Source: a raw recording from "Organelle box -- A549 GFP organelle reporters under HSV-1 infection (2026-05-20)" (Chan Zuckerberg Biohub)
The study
Live A549 human lung adenocarcinoma cells, each well carrying one GFP-tagged organelle marker, were left uninfected or infected with mCherry-tagged herpes simplex virus 1 (HSV-1) at MOI 3 and imaged on a spinning-disk confocal every 3 h.

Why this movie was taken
It is one of 9 uninfected control fields (well D5) for the RAB11A marker, to be compared with 16 infected fields (well C5). Nobody chose it for what it shows; it may be uneventful. Four panels of one field: top left, GFP-RAB11A (recycling endosomes), a maximum projection that may not span the cells' whole depth; top right, label-free phase reconstructed from brightfield, one plane; bottom left, the virus's mCherry channel, one plane (no virus was added to this well); bottom right, Hoechst (DNA), one plane. Scale 0.349 µm per pixel. Only 8 frames, at 0, 3, 6, 9, 12, 15, 18 and 21 h after virus was added to the infected wells; cells can move, divide or detach unseen between frames. Fluorescence is shown at fixed contrast with gamma 0.7, and the brightest parts can saturate. Bleaching, drift and focus are uncorrected. Fields of one well may overlap and are not independent replicates.

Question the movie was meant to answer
Without virus, how do the RAB11A signal, the cells and their nuclei look over 21 h, and what, if anything, changes?

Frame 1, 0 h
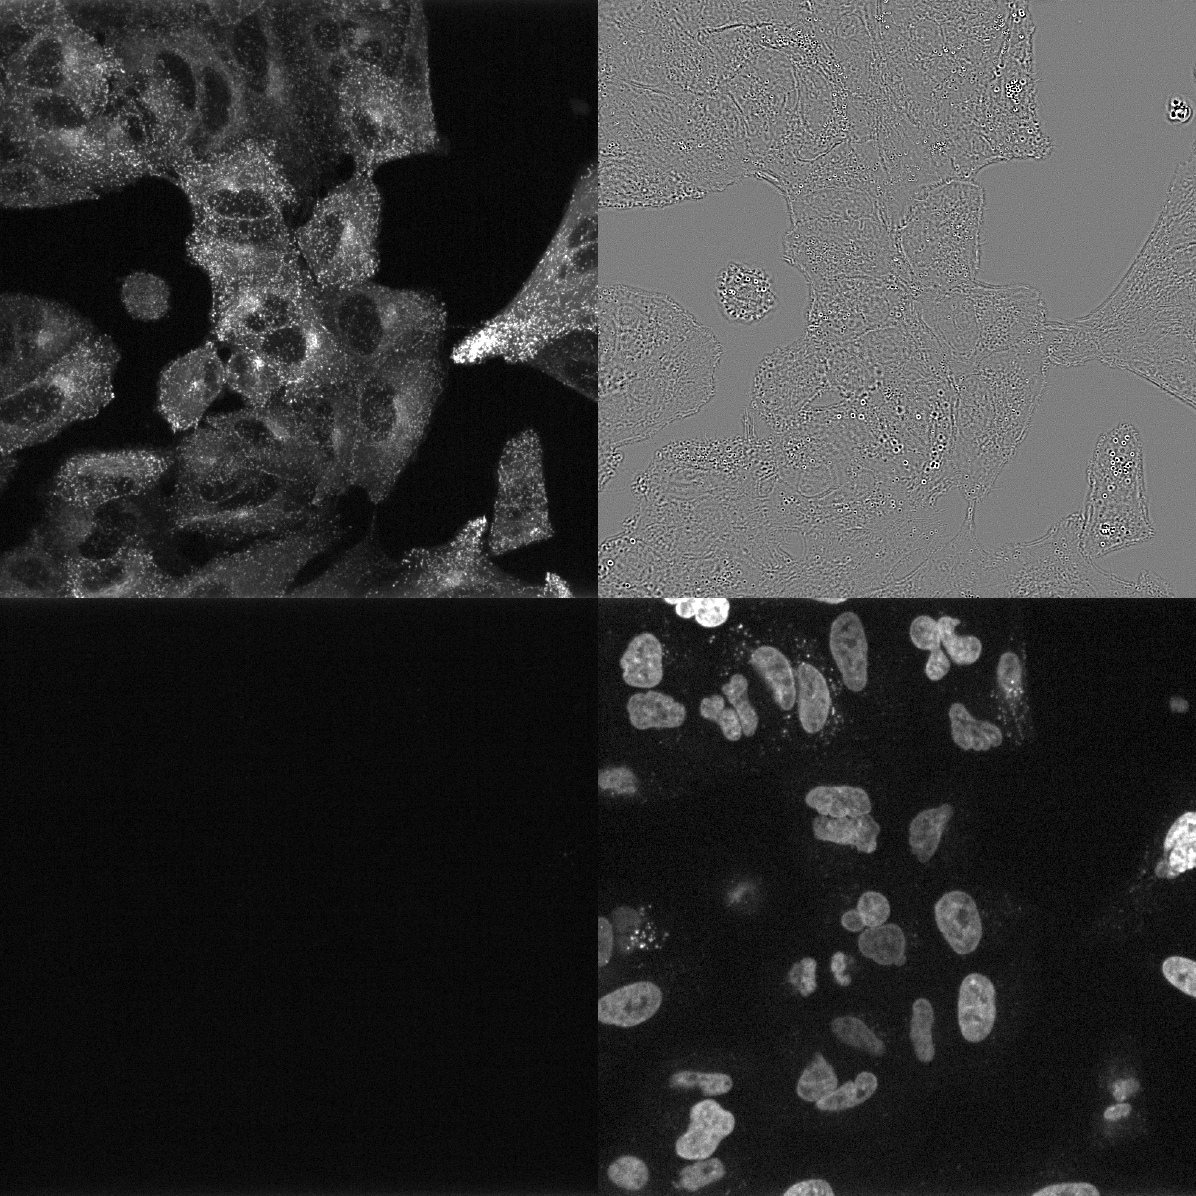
These A549 cells, an epithelial line from a lung adenocarcinoma, are in a steady state of membrane traffic. RAB11A is a small GTPase that, when GTP-bound, sits on recycling endosomes and recruits effectors and motors that return internalised receptors and adhesion proteins to the surface. In other work, HSV-1 takes its envelope from recycling endocytic membranes (PMC8262985), so these virus-free cells set the baseline, and the mCherry channel is dark as expected.

GFP-RAB11A marks scattered puncta throughout the cytoplasm, and several cells also gather it beside the nucleus, where recycling endosomes typically cluster around the microtubule-organising centre. One elongated cell packs it into the narrow tip that reaches the main island's edge, probably polarised delivery to a protrusion or contact, although a thicker tip would also brighten the projection. Marker level varies from cell to cell.

The cells form a spread, subconfluent island with free edges, plus a few isolated cells, one rounded and granular. Two small neighbouring cells in the island carry compact, ragged chromatin masses about 13 µm apart, so they have probably just divided. Many nuclei are smooth ovals in interphase, but others are lobed or clustered in pieces, so nuclear abnormality is present without virus, perhaps from earlier faulty mitoses. Hoechst also labels cytoplasmic specks around some nuclei, possibly dye trapped in lysosomes or mitochondrial DNA. No metaphase plate is visible.

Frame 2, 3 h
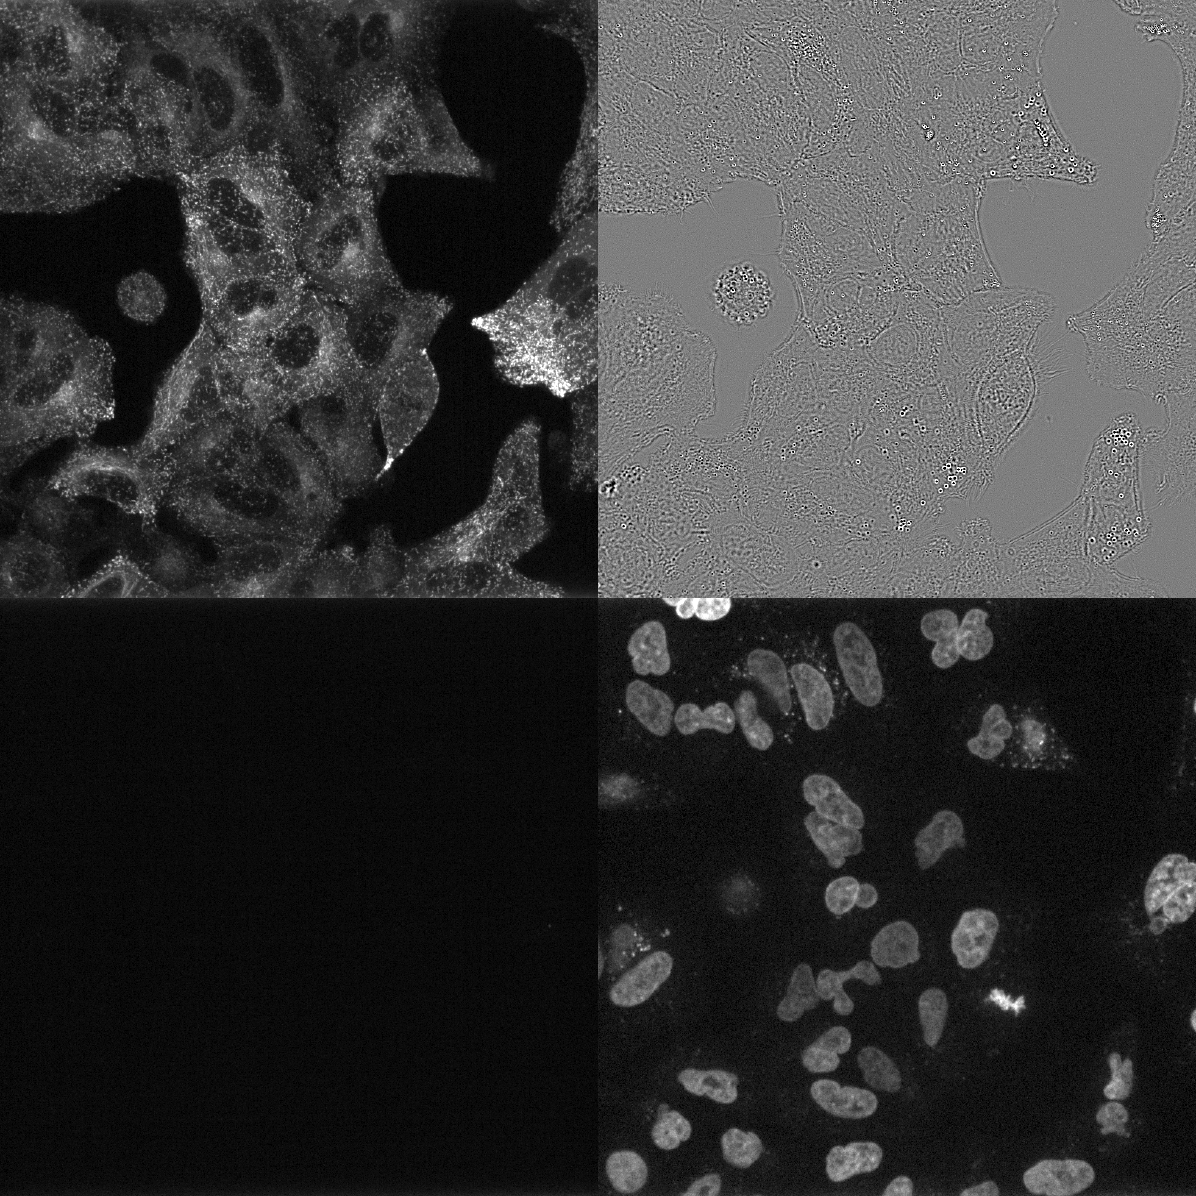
One cell on the island's free edge has entered mitosis. The oval interphase nucleus there at 0 h is now a compact, very bright, slightly ragged chromosome plate, indicating late prometaphase or metaphase. The cell has drawn into a lens shape, leaving fine fibres over the vacated ground, probably retraction fibres, and GFP-RAB11A no longer outlines a nucleus, as expected once the envelope breaks down. The plate lies roughly across the cell's long axis, so division would probably run along it. RAB11A is concentrated at the two pointed ends, perhaps in membrane at remaining adhesions, though thickness may add to the signal.

The two small cells with compact chromatin at 0 h have spread, and their nuclei are now larger but misshapen: one is indented and the other is three lobes joined by narrow bridges. If they were new daughters, the lobing arose as nuclei reformed after division.

The elongated cell has lost its touch with the island and exchanged its narrow tip for a broad front, with RAB11A puncta spread across it; this modestly favours real recruitment to a protrusion over a merely thick tip. Elsewhere puncta and perinuclear clusters persist, and mCherry stays dark.

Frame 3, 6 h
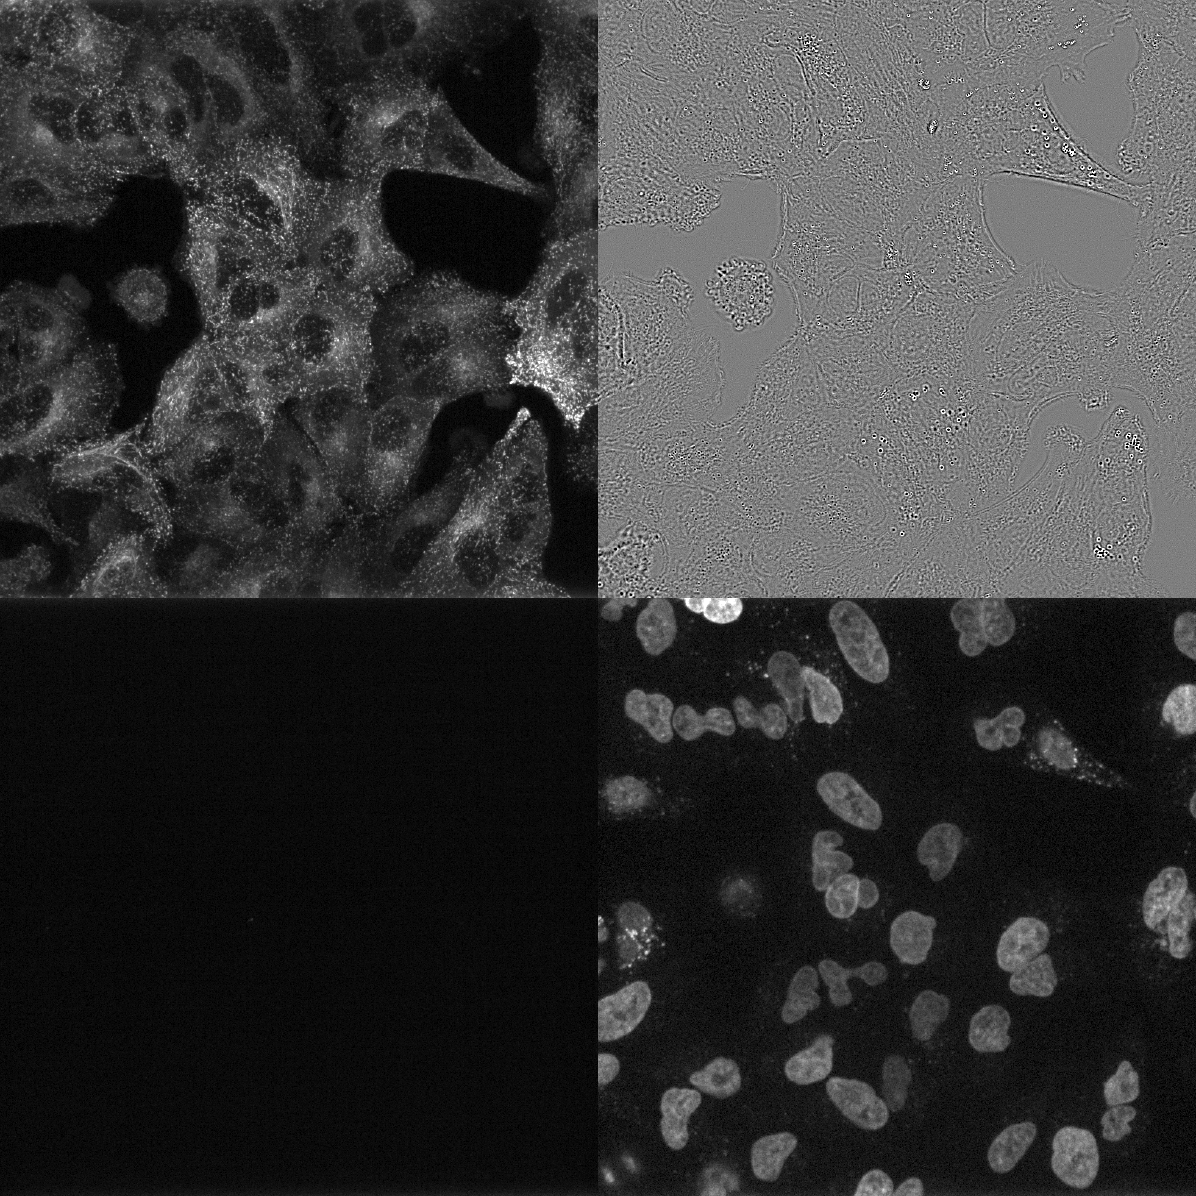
The mitotic cell has finished dividing. Its chromosome plate is gone, and two smooth interphase nuclei, probably the daughters, now lie about 24 µm apart, roughly along the mother's long axis as expected. One sits against a neighbour's larger nucleus. GFP-RAB11A is again excluded from the nuclear areas, and the bright foci at the mother's pointed ends have gone as the region flattened. In other cells RAB11 endosomes traffic into the furrow and midbody during cytokinesis (PMC3310825), but that step fell between frames here.

A second cell, at the lower corner of the field, is now dividing: its round nucleus has become two small, parallel chromatin bars about 9 µm apart in a rounded-up, granular body, consistent with anaphase or telophase partly out of focus.

The cells are also closing the gaps. The island has regained contact with the RAB11A-rich cell across the gap, whose puncta remain densest along that side, perhaps recycling adhesion proteins to the contact. Another cell has stretched a long process to the opposite sheet. Its Hoechst specks extend along that process, which supports cytoplasmic organelles or mitochondrial DNA over background.

Multilobed nuclei persist without breaking up, the rounded cell stays isolated, and mCherry remains dark.

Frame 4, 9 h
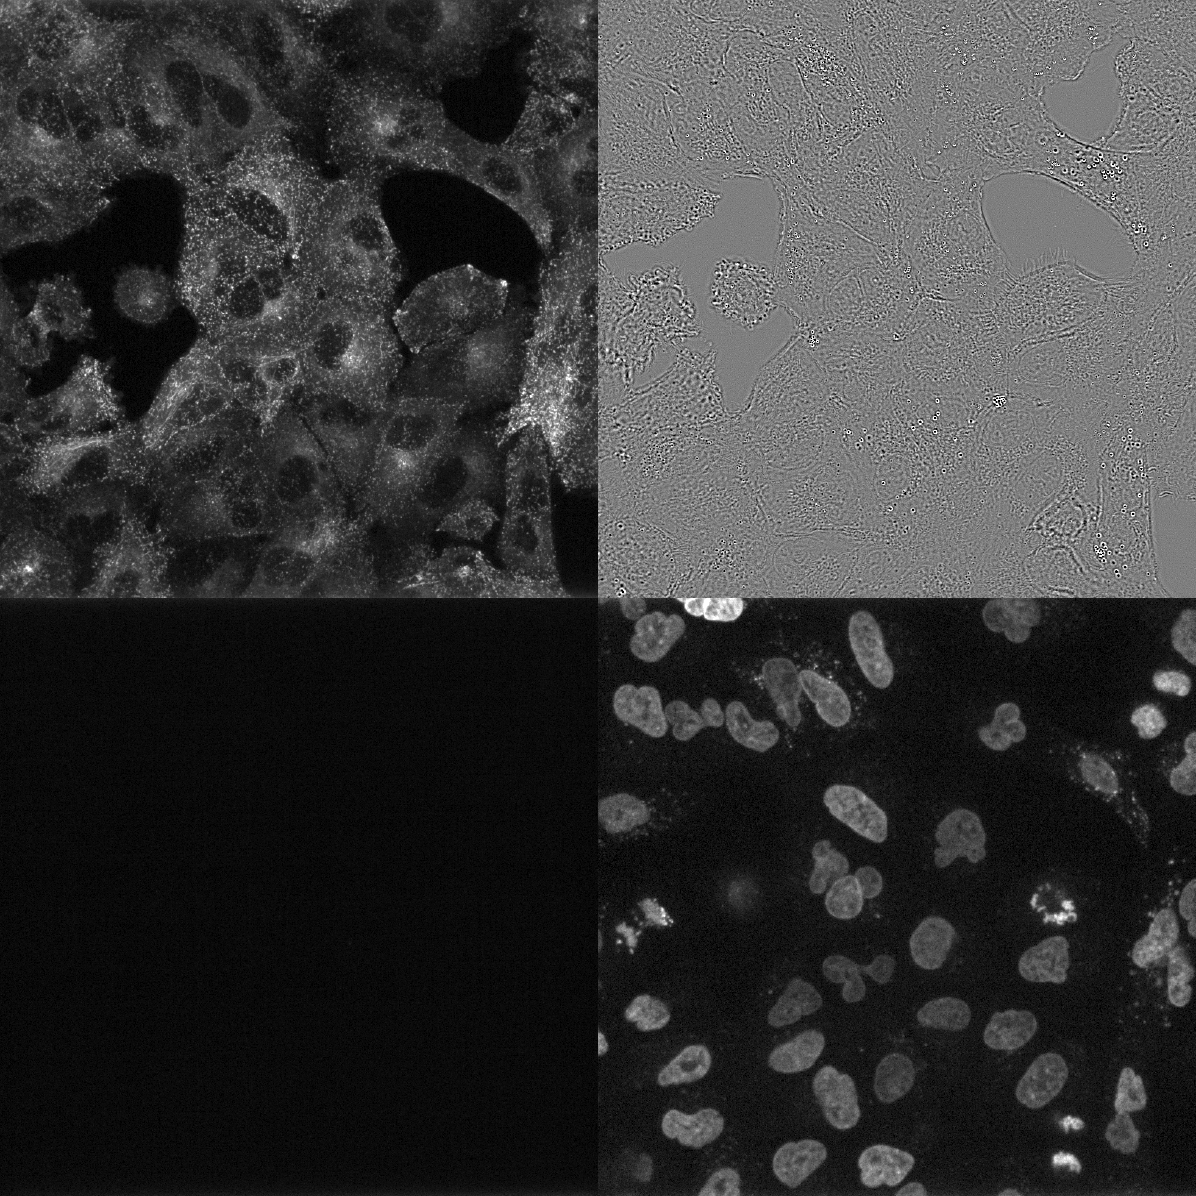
Several cells have entered or passed through mitosis, so this virus-free culture is still proliferating. One, probably the larger-nucleus neighbour of the 6 h daughter, has condensed its chromosomes into an open ring, consistent with prometaphase. Its nuclear shadow in GFP-RAB11A has gone, and it has drawn in, leaving fine fibres along the gap, probably retraction fibres. RAB11A again brightens its corners, as in the 3 h mitotic cell, consistent with membrane at remaining attachments.

Near the lower free edge, a large interphase nucleus has become two compact chromatin masses about 13 µm apart in two separately outlined cell bodies, indicating late anaphase or telophase with cytokinesis under way. At the opposite edge of the field, a cell that carried Hoechst specks at 6 h is also dividing: two chromatin masses lie about 12 µm apart in a contracted, furrowed body, and its contraction has opened a gap beside it. The masses look ragged, but specks beside them contribute, so the raggedness alone does not show missegregation. Two small, bright nuclei near the upper gap are probably new daughters.

The cell caught separating chromatin at the lower corner at 6 h has flattened and regained a bright perinuclear RAB11A focus. The process-bearing cell has broadened into a bridge, lobed nuclei persist, and mCherry stays dark.

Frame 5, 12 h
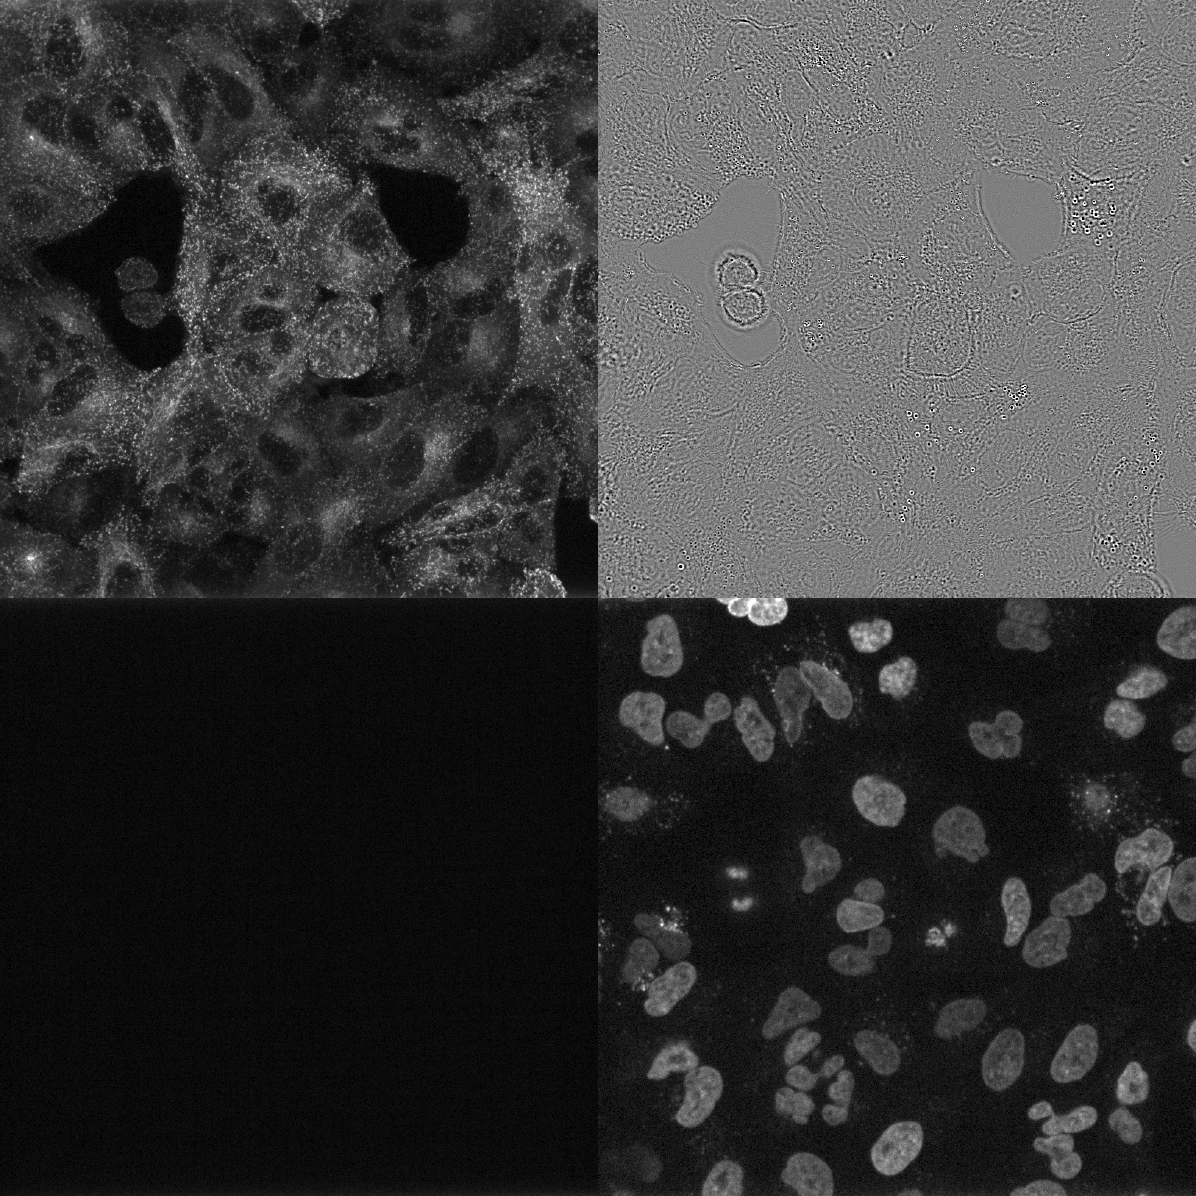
Division continues, and the mitoses caught at 9 h have ended. The ring-stage cell has probably produced the two nuclei now about 23 µm apart on either side of its interphase neighbour; its retraction fibres have gone as the cells respread and the gap narrowed. Near the lower free edge, the two telophase masses have become multilobed nuclei in flattened cells, one with a small separate chromatin body beside it. In the lower sheet, a bilobed nucleus has given way to a cluster of chromatin lobes, with two perinuclear RAB11A foci where there was one, probably another mitosis that fell between frames. Both sites support the idea that lobed nuclei arise at mitotic exit, perhaps when chromosome groups are enclosed separately.

Other divisions look cleaner. Near the top, a long oval nucleus has been replaced by two small, bright, unlobed nuclei about 18 µm apart. The speck-bearing cell has left two dim nuclei, each with Hoechst specks beside it, so both daughters inherited the labelled organelles.

The isolated rounded cell was alive: it is now two touching round bodies with compact chromatin about 11 µm apart, consistent with telophase and cytokinesis. In the central island another cell has rounded and lost its nuclear shadow; its ragged chromatin clumps suggest prometaphase or a disordered mitosis. The upper gap has closed, and mCherry stays dark.

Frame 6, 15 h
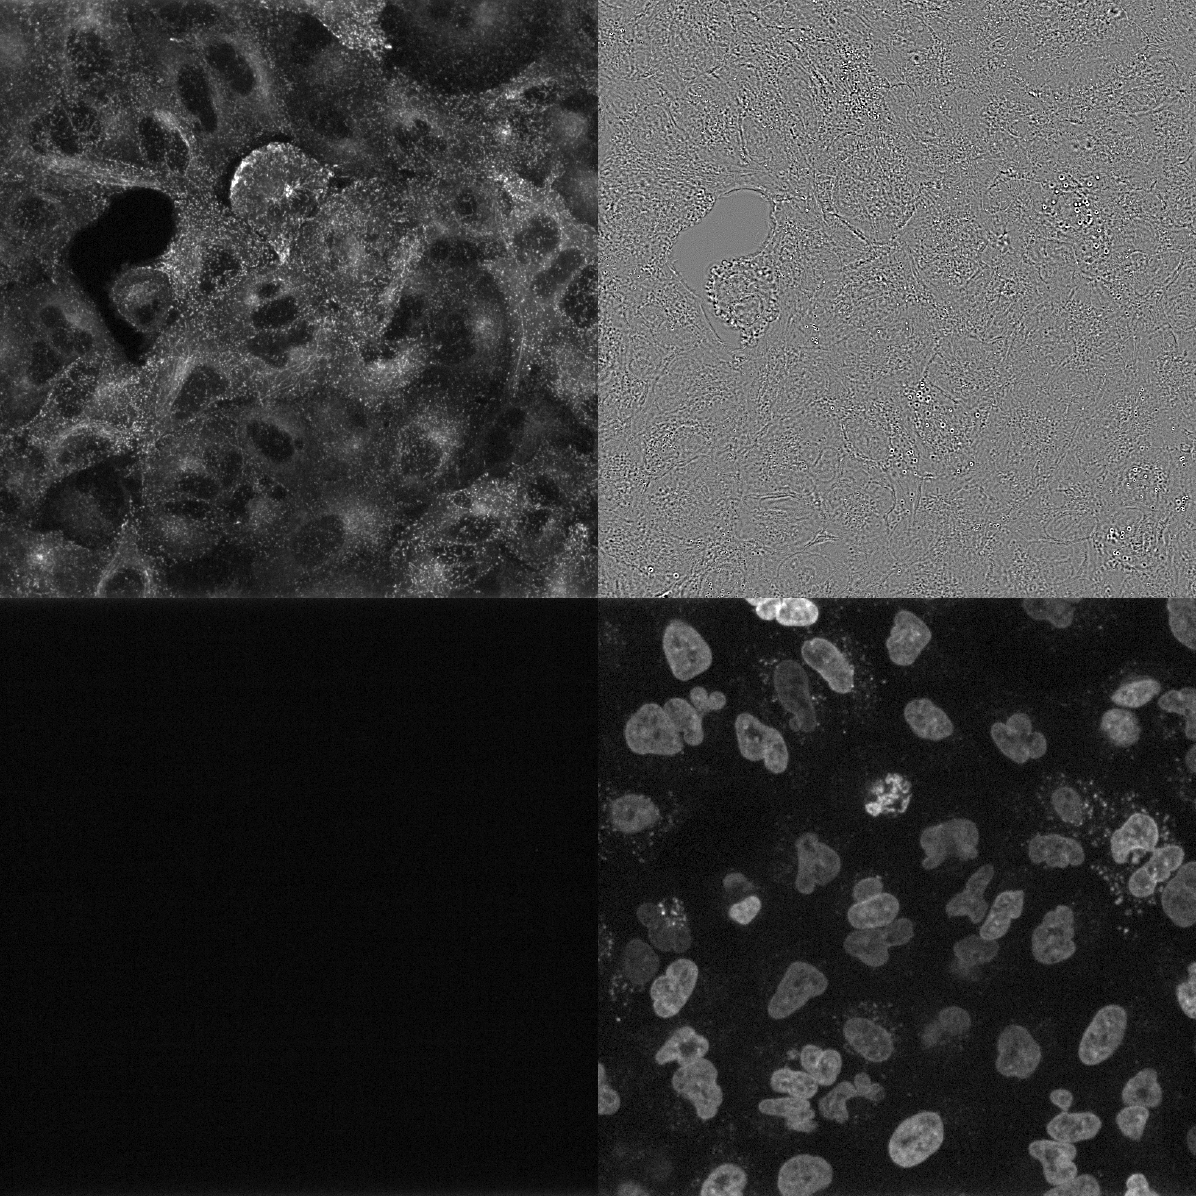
The culture is still cycling as it nears confluence. In the central sheet, a smooth interphase nucleus has condensed into separate thread-like chromosomes, indicating late prophase or prometaphase. GFP-RAB11A no longer outlines that nucleus as the cell draws in, and it brightens along one margin and at the pointed ends, as in earlier mitotic cells.

The telophase pair in the remaining gap now appears as one granular, attached body with a single outline in phase. Its two chromatin masses have reformed as interphase-like nuclei about 10 µm apart, one dimmer and probably out of focus. The cleavage furrow may have regressed, leaving a binucleate cell, but overlapping daughters would look similar. The rounded central cell has respread, and irregular nuclei nearby may be its daughters. The paired small nuclei near the top have enlarged and moved from about 18 to 29 µm apart, consistent with early G1 daughters.

The right-hand gap has closed, and the bright RAB11A band beside it has dispersed, perhaps because those cells thinned as they spread. Lobed nuclei persist and mCherry stays dark.

